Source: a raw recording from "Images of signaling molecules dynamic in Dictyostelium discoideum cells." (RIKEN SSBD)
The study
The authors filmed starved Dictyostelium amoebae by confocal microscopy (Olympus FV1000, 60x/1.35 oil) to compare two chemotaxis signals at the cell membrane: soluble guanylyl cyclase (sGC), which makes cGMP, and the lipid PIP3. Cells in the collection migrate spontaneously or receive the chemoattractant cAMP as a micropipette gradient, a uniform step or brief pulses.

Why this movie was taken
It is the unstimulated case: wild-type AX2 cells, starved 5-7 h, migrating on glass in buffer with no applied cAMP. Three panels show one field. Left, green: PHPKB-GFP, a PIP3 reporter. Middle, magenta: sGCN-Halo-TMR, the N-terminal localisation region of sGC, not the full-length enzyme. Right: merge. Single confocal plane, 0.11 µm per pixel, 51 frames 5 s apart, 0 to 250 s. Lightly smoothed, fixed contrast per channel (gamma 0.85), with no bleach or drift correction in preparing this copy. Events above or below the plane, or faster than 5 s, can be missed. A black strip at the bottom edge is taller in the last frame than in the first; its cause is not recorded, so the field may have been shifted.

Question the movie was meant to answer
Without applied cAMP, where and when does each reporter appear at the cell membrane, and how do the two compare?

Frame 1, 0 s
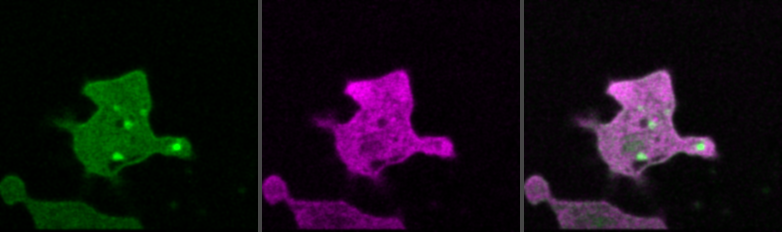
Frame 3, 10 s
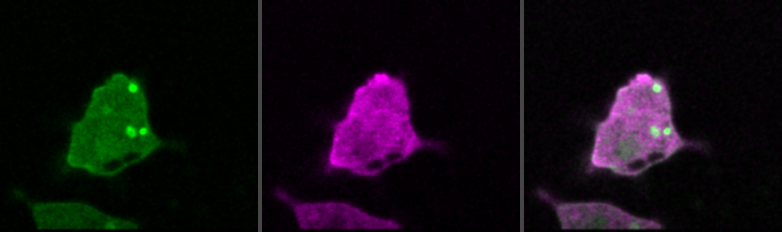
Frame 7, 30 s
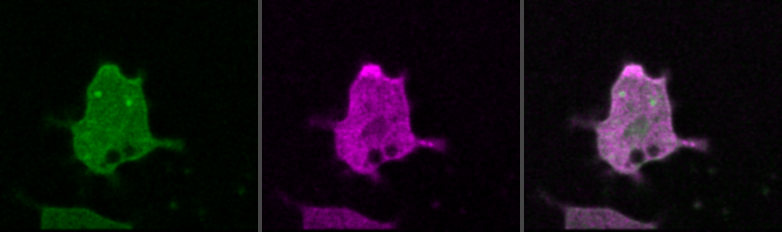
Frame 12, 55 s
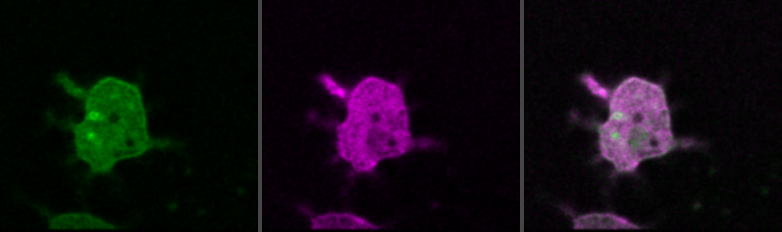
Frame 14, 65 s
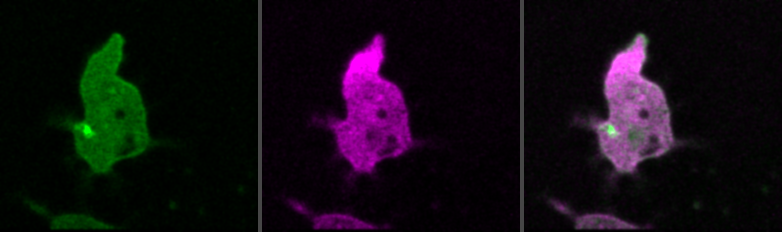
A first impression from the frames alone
One basal corner re-fires again and again, about every 35-40 s late in the movie, where the first arm had been. Seen: the broad arm at 0 s retracts to a thread at this corner. The thread stays visible to about 75 s. sGCN then lights this flank or corner at 90-95 and 105 s, fills a lobe there at 130-140 s, marks it again at 165 s, and a process, knob and lobe form there at 200-225 s. Onsets near 130, 165 and 200-205 s are spaced by about 35-40 s. Between episodes the site is smooth and nearly unmarked. Inference: the cell may keep a local memory of the site (an adhesion or retraction fibre, membrane curvature, cortical composition), with a refractory period setting the interval. Three late intervals in one cell cannot establish periodicity, and corners may simply be favourable geometry. My earlier notes treated these as unrelated fronts.

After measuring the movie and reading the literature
One cell corner reactivates; no proven rhythm
In one crawling amoeba, a front-type signal came on four separate times at the corner where an earlier arm had been withdrawn, twice together with a new lobe, but four bursts in one cell cannot show a rhythm or a memory of the place, and another corner with a similar faint thread stayed mostly quiet.

The decisive tests are missing: only one unstimulated cell was available, and neither adhesion nor actin was imaged in it. The one matched comparison possible inside the cell counts against a simple thread explanation.

What is seen is local reuse. In one cell, the right rear corner gave four sGCN bursts after 30 s (95-105, 130-140, 165 and 215-225 s), while the lower-left corner and middle of the base gave none at thresholds of 1.4-1.6. Two of the four came with full lobes, close to where the arm at 0 s had been: centroids 0.7-1.6 um apart, axes up to 29 degrees different. The burst at 165 s is a single frame. The result weakens at a lower threshold, where the lower-left also lights early and late, and with a ratio to PIP3. Four of four bursts at one of two corners is P=0.125.

The spacing is unsettled. The reader's last interval counts a protrusion; sGCN enrichment followed it, while the PIP3 rim came first. Treating 95 and 105 s as one burst gives 35, 35 and 45-50 s, more regular than exponential (P 0.02-0.04); splitting them removes this (P 0.13), and a 15 s dead time weakens both. Three intervals grouped after looking cannot decide. A published sGC refractory period of 10-20 s would not by itself impose 35-45 s.

The corner is not blank between bursts: a dim thread stays outside it throughout, two to three times above smooth-edge controls. The lower-left corner keeps a comparable thread yet stays mostly quiet. A thread is therefore not sufficient, and its role is untested.

A whole-cell test of 13 episodes hints at positional memory over 20-80 s (P 0.004; 0.02 without this corner), fails at 10-40 s at that threshold, and also picks up slow movement of the front. The gradient movie shows no excess beyond its front bias.

Could processing have made it? Drift is 1 px or less by debris up to frame 15 and about 1 px to frame 32; later it is too faint to measure. Light smoothing and fixed contrast cannot create lobes. A single confocal plane can: parts of the process at 200-205 s, and the thread itself, may be out of focus, and events between 5 s frames are missed.

The nearest opened work is van Haastert 2021. What remains is one example, in one cell, of reuse at a rear corner over about two minutes. Irregular excitable bursts at a favourable corner is the preferred reading; coincidence remains plausible.

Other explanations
1. Coincidence or ordinary de novo side/rear protrusions (about 25%). For: about 15% of pseudopods in starved cells are de novo from the rear 70%; 4 v 0 bursts at two corners is P=0.125. Against: two lobes return close to the first arm.
2. Cortical memory of earlier protrusions (about 15%). For: in the whole cell (13 episodes) new ones start nearer to those that ended 20-80 s before than shuffled angles give, 29 v 47 degrees, P=0.004; without the corner 20 v 31, P=0.02. Against: at 10-40 s it fails (P=0.17, and 0.13 without the corner), although it passes at the higher threshold; one cell; front drift also gives such clustering; the 75-80 s gap from the 10-15 s retraction to 90-95 s exceeds published decay (28 s, then 13 s half-time).
3. Local 35-45 s clock (about 7%). For: merged onsets, P=0.02-0.04. Against: only 3 intervals, grouping chosen after looking, weaker with a dead time.
4. Cell-wide pulses or secreted cAMP (about 2%). For: corner and upper left are both lit at 95, 135, 165 and 225 s. Against: areas do not correlate (rho 0.05, P=0.5); corner v top is 0.26, P=0.09.
5. Drift, focus or display artefact (about 1%): checks.

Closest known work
Nearest: PMC7877599 (passages opened), van Haastert 2021. Same: starved Dictyostelium reuse a previous pseudopod position (autocorrelation 28.7 s), and de novo rear pseudopods occur. Different: the memory concerns alternating splitting pseudopods at the front and holds about 28 s before decaying. Left as new: sGCN bursts at a rear corner with a thread, over about 2 minutes, in one cell.
PMC3310873 (passages opened), Cooper 2012. Same: excitable bursts, local inhibitor, longer local memory. Different: zig-zag model and outlines, no sGC.
PMC10933043 (passages opened), review. Same: sGC excitability. Different: no site reuse in the passages read.
PMC8479871 (passages opened). Same: geometry can pin excitable waves. Different: PIP3, actin-inhibited cells.
PMC2668753 (passages opened). De novo pseudopods arise where there was no recent activity, in nearly random directions; this contrasts with reuse.
PMC7465517: search abstract only.

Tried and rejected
Glass-registered kymographs of radius, sGCN and PIP3. Fixed-box thread intensity, replaced by edge-aligned profiles with flank and mid-base controls. Base registration as a drift measure, replaced by debris. Latrunculin episodes: no pairs, so the printed P values are meaningless. Cell-wide synchrony: no correlation with the upper left. Literature searches found no fibre-guided reuse in Dictyostelium in titles and abstracts.

